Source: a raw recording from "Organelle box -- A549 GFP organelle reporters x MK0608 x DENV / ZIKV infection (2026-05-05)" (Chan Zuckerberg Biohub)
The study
Live A549 human lung adenocarcinoma cells carrying a GFP organelle marker and an mCherry virus reporter are imaged in 3D every 6 h, with or without dengue or Zika virus, in the antiviral MK-0608 (a blocker of viral genome replication) or its solvent DMSO.

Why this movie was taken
It is one field of well G3, uninfected cells with 30 µM MK-0608, a drug control without virus. The same marker was filmed in uninfected DMSO and Zika-infected DMSO wells. Nobody chose it for what it shows. Top left: GFP-G3BP1, a stress granule marker (maximum projection, perhaps not the cells' whole depth). Top right: label-free phase, one plane. Bottom left: mCherry pAL17, a Zika translocation sensor; from general knowledge, such sensors are anchored in the endoplasmic reticulum and enter the nucleus once cut by the viral protease. Bottom right: merge, GFP green, mCherry magenta. Four frames, at 0, 6, 12 and 18 h after the first; 0.353 µm per pixel. Fluorescence is reduced in size, at fixed contrast with gamma 0.7, and the brightest parts can saturate. Bleaching, drift and focus are uncorrected. Cells can move, divide or detach unseen between frames; fields of one well may overlap.

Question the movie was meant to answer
In uninfected cells given MK-0608, how are G3BP1 and the Zika sensor distributed, and do they, or the cells' number and shape, change over 18 h?

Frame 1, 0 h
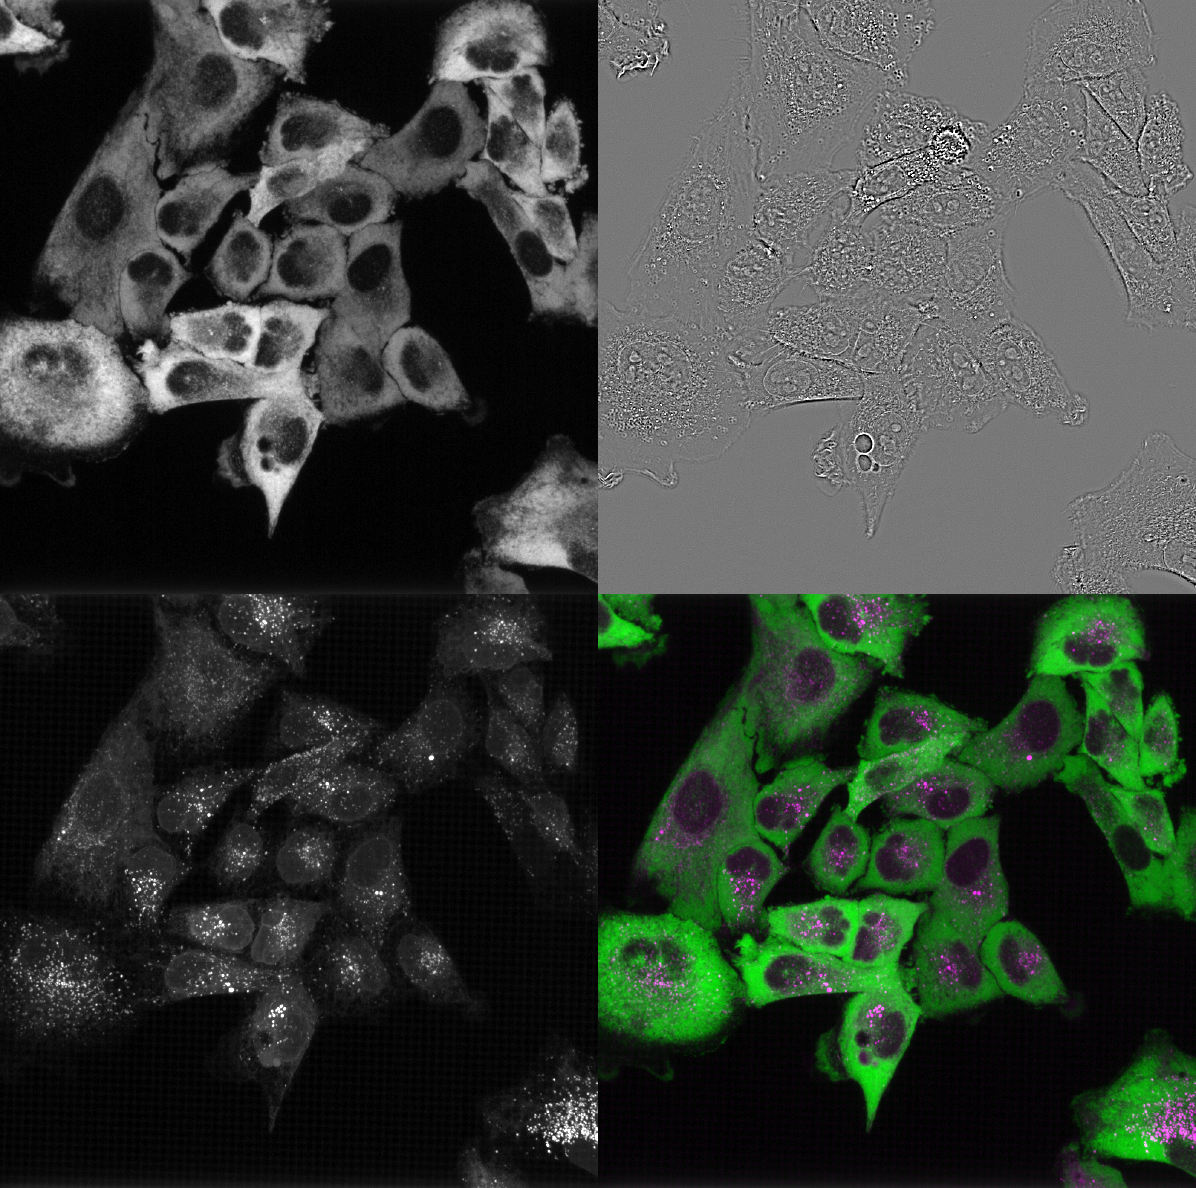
These A549 lung carcinoma cells report two systems at once. G3BP1 is a cytosolic RNA-binding protein; when stress stalls translation initiation, it gathers on released mRNAs and condenses them into stress granules. The Zika sensor is thought to sit in the ER membrane until viral protease cuts it and frees its mCherry part to enter the nucleus. With no virus here, the field tests whether MK-0608, a nucleoside analogue aimed at the viral polymerase, disturbs either system or the cells themselves.

At this first time point the cells look unstressed. G3BP1 fills the cytoplasm smoothly and is largely kept out of the nuclei, with only a few tiny specks and no large granules, so translation is probably not broadly arrested. Its level differs between neighbours, most likely through unequal transgene expression. The sensor forms a faint cytoplasmic haze and many bright puncta clustered beside nuclei, without matching G3BP1 foci; these may be lysosomes, whose proteases mCherry resists (PMC10085801), or aggregates. Over most nuclei the haze is about as strong as in the cytoplasm beside them. It could come from ER above or below them in projection or from a small uncleaved or free nuclear pool, and it sets the baseline.

Nearly thirty cells, counting those cut by the edge, spread in loose islands over a little more than half the field. Several have lobed nuclei, two at the margins are very large, and one tapered cell holds vacuoles that exclude G3BP1.

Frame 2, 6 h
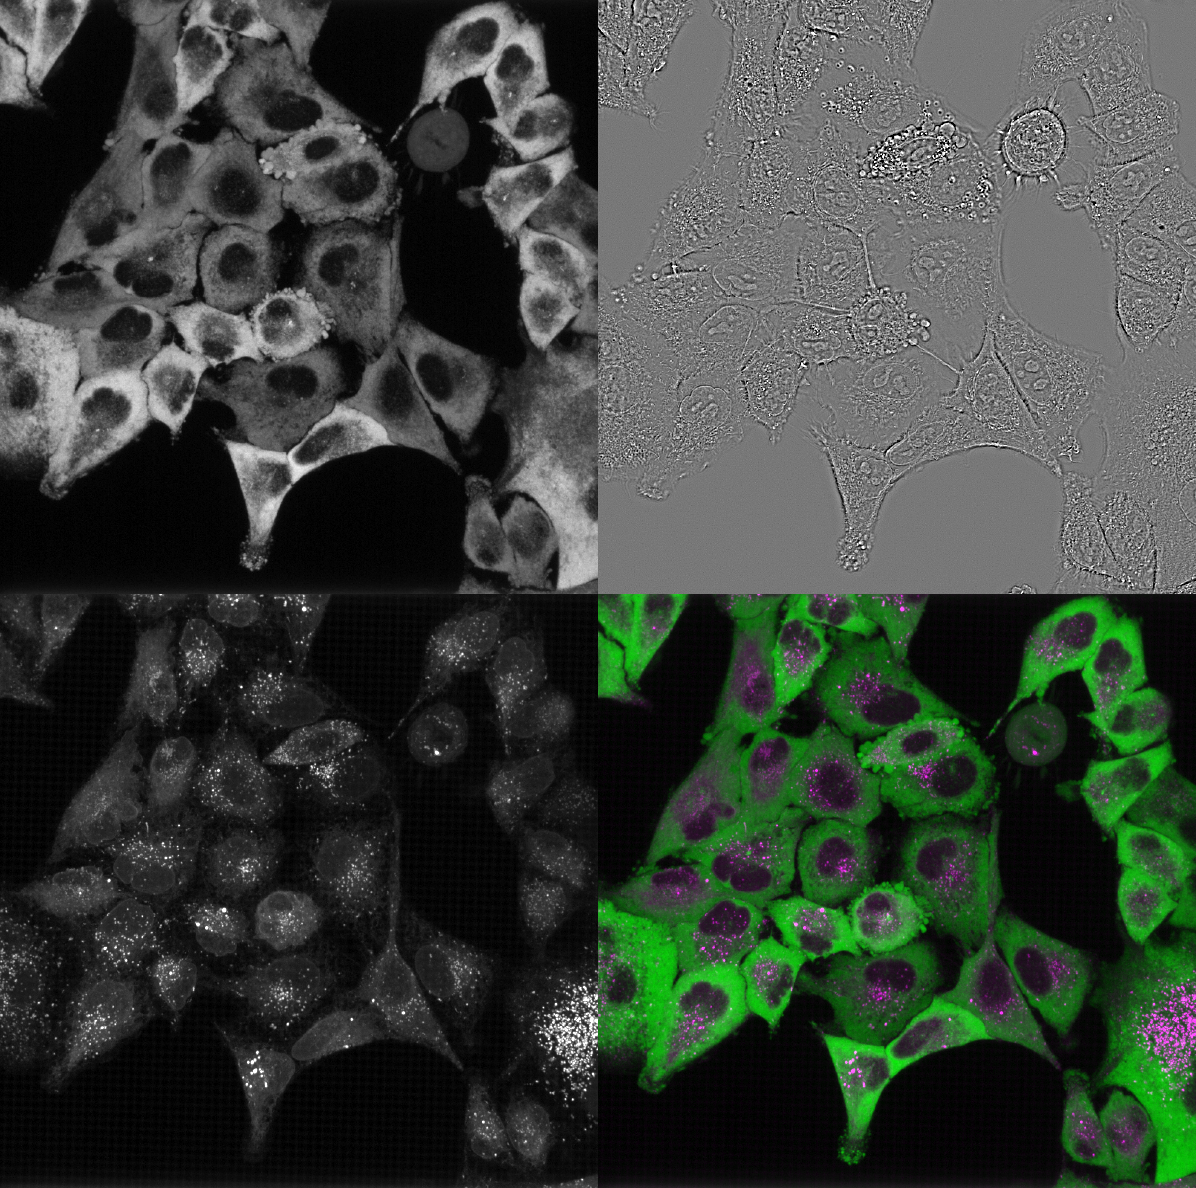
The population is still cycling and rearranging under MK-0608. One cell has entered mitosis: it has rounded up to about 22 µm on retraction fibres, and its nucleus is no longer an empty oval. A flat, interphase cell with modest G3BP1 and one unusually large sensor punctum lay at this spot at 0 h and is probably the same cell, since the rounded one still carries such a punctum. G3BP1 now fills it evenly except for a thin central bar, probably the metaphase plate, which fits nuclear envelope breakdown. The sensor is weakest around that bar and its puncta lie to either side, as expected if ER and vesicles are kept out of the chromosomes and spindle; freed sensor is not gathering there.

About forty cells are now in view. Close pairs of similar small cells suggest divisions between frames, though migration into the field also contributes, and the large puncta-rich cell at the edge has come further in. Two cells bleb conspicuously: an elongated one, smooth-sided at 0 h, against a neighbour, and a round one joined to others by thin straight strands. Their nuclei remain intact, so they may be shifting adhesion or respreading after division, but early death is possible.

G3BP1 stays diffuse with only rare specks, and sensor puncta remain perinuclear, showing no sign of a broad stress response or sensor cleavage.

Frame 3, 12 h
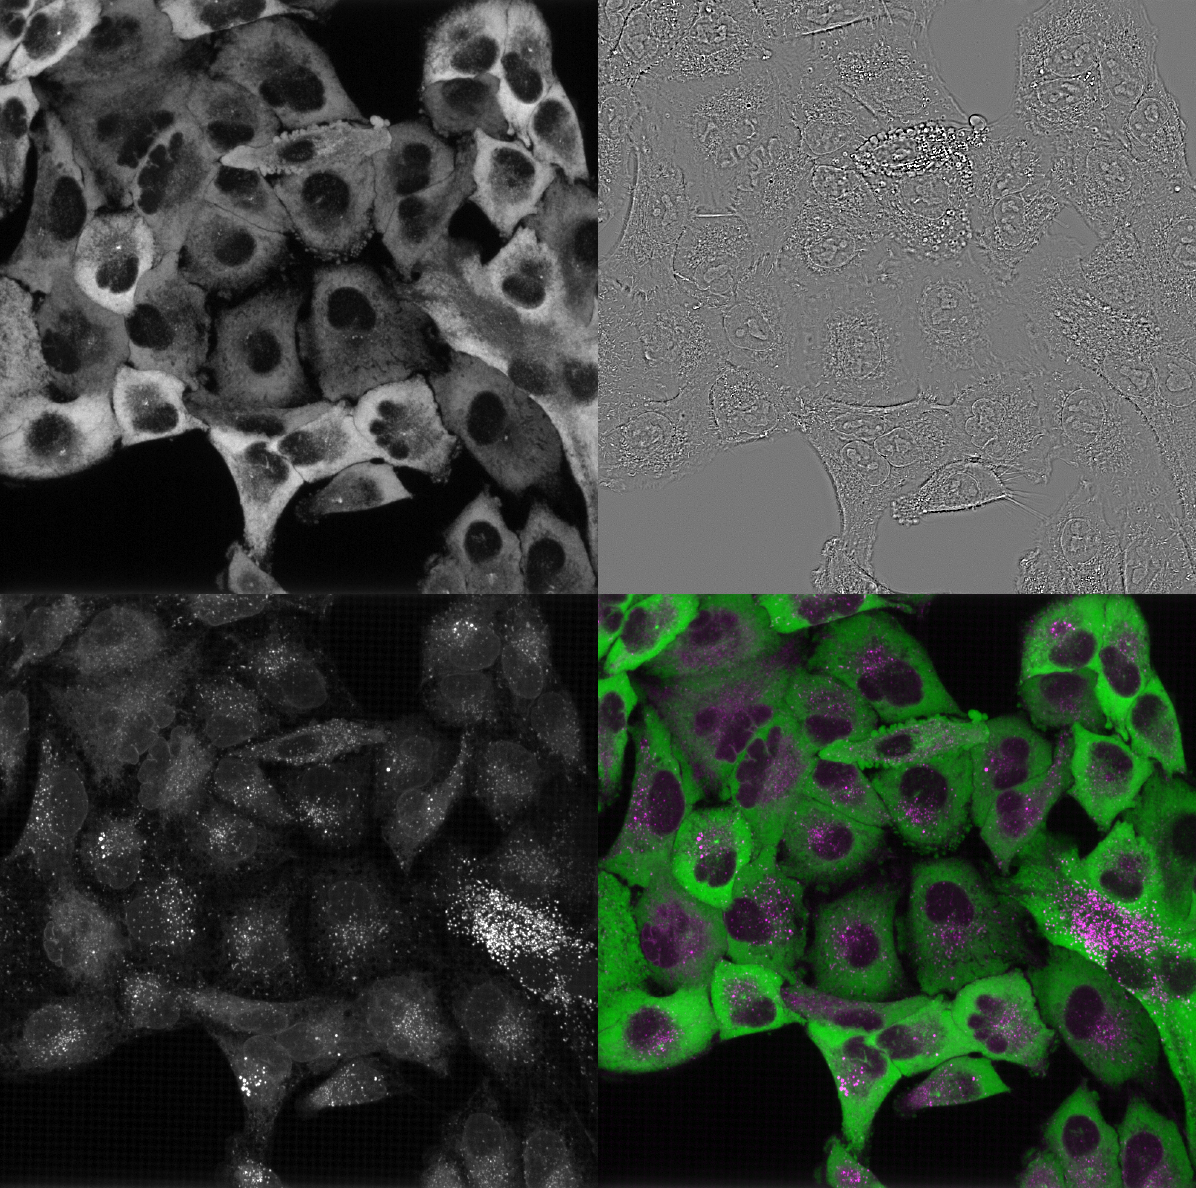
The cells are now mainly spreading rather than multiplying in view: about forty remain, as at 6 h, yet they cover roughly four fifths of the field instead of two thirds. The rounded mitotic cell is gone, and beside its former place lie two neighbours with similarly modest G3BP1 and separate nuclei. They are probably its daughters, respread after completing division: one carries a large sensor punctum like the one in the mitotic cell, though the link was not seen directly. The large puncta-rich cell has stretched inward among its neighbours and now shows two nuclei beside its puncta, so it may have failed cytokinesis earlier or fused.

The elongated blebbing cell still has an intact nucleus and retains G3BP1. Persistent blebbing weighs against rapid lysis but does not rule out slow damage. The rounder blebbing cell can no longer be identified.

Deeply lobed nuclei are now conspicuous in several cells. The most striking are in two flat, equally dim neighbours that face each other across a thin border, each with a nucleus split into several lobes; they could be sisters from one faulty division, but no such division was caught. Some lobed nuclei were present at the start, so a drug effect is unproven. Faint sensor rims around nuclei and their lobes fit ER and nuclear-envelope anchoring. G3BP1 remains diffuse with isolated specks, and the sensor shows no general shift into nuclei.

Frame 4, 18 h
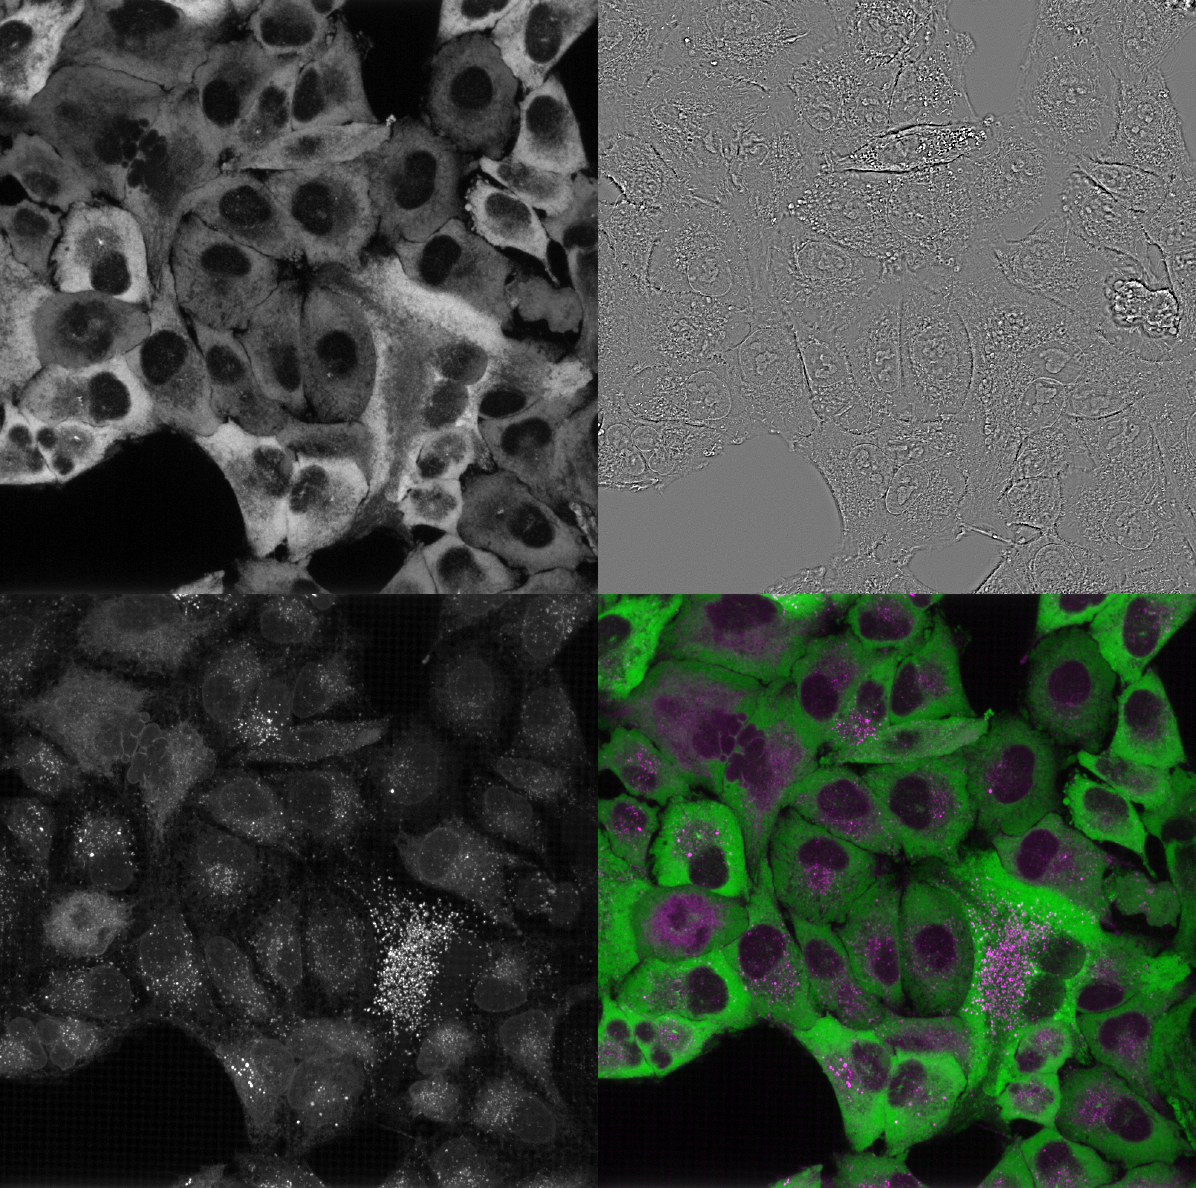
The sheet keeps tightening and gaining cells, now roughly fifty and covering most of the field, as neighbours close gaps through migration and division. One cell is caught dividing: beside the large puncta-rich cell, a rounded body is pinched into two similar halves, about 23 µm long overall. Diffuse G3BP1 fills both halves with no excluded nucleus, sensor puncta gather near the furrow, and blebs stud the two ends. That fits cytokinesis, when blebbing at the poles is normal in other cells (PMC8654997), better than death, though without a DNA label or a later frame death is not excluded. Two small cells with matching, high G3BP1 sit close together and may be recent daughters; their parent cannot be identified, because more than one high-G3BP1 cell lay nearby at 12 h. The large puncta-rich cell has crept fully among its neighbours, with its puncta still beside its two nuclei.

The elongated cell has lost nearly all its blebs and keeps its nucleus, so slow damage looks less likely.

Lobed or multipart nuclei persist, outlined by sensor rims; they are also common in uninfected DMSO fields filmed alongside, so MK-0608 is not needed for them. G3BP1 still forms only rare specks, and the sensor shows no general nuclear shift, so neither widespread granule assembly nor sensor release appeared at any sampled time.

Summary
G3BP1 is a cytosolic RNA-binding protein that condenses into granules when stress stalls translation initiation. The Zika sensor should stay in the ER until viral protease frees its mCherry part to enter the nucleus. At 0 h nearly thirty A549 cells, in loose islands, held diffuse G3BP1 with rare specks, and sensor as faint haze plus perinuclear puncta. By 6 h one cell had rounded into apparent metaphase: G3BP1 filled it except for a thin central bar, which the sensor also avoided. At 12 h two respread neighbours lay near its former place, probably its daughters, one carrying a similarly large sensor punctum. About forty cells were in view at 6 and 12 h and fifty at 18 h, while cell cover rose from 57% to 86% of the field through spreading, migration and division. An elongated cell blebbed at 6 and 12 h but had largely smoothed by 18 h with its nucleus intact. At 18 h another cell was pinched in two with blebs at its poles, probably cytokinesis. Neither widespread granules nor a general nuclear sensor shift appeared.

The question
In this field, G3BP1 stayed diffuse, cytoplasmic and mostly outside interphase nuclei in all four frames, and the sensor stayed as haze, nuclear rims and perinuclear puncta. Its haze over nuclei was about equal to that beside them throughout (median ratio 1.1 at 0 h, 0.9 at 18 h). In a Zika-infected DMSO field the same ratio rose from 0.9 to 1.4–1.8 and bright G3BP1 foci multiplied from 12 h, so both responses would have been visible here. Cell number rose by about 70%, although migration contributes, and the sheet became more continuous; two uninfected DMSO fields also filled in. The brightest G3BP1 and puncta dimmed, but they did so in DMSO too, which fits bleaching, spreading or dilution by division rather than the drug. The movie answers the question clearly for gross distribution. With only one well per condition, a small drug effect on growth or shape remains open, and granules that form and dissolve within 6 h would be missed.

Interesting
First, many nuclei are lobed or multipart, most strikingly in two apposed flat cells at 12 and 18 h whose lobes are outlined by sensor rims. Uninfected DMSO fields show similar nuclei about as often, by a crude shape measure, so this is probably a trait of this cell line or reporter rather than of MK-0608. Faulty segregation or altered nuclear envelope structure could cause it; the cause is unknown. Compare parental A549 cells with a DNA dye and lamin stain, and film mitoses every few minutes.

Second, the large cell carries far more sensor puncta than its neighbours and two nuclei at 12 and 18 h. It may be polyploid after failed cytokinesis, or fused, and rich in lysosomes holding mCherry. I am confident of the puncta, less so of their identity. Stain LAMP1 and DNA, and measure puncta per cell volume.

Third, the elongated cell lost its blebs after at least 6 h, suggesting reversible cortical contractility rather than apoptosis. I am moderately sure, because its identity rests on position and shape. Film faster with a caspase reporter and inhibit ROCK, which drives such blebbing in other cells.

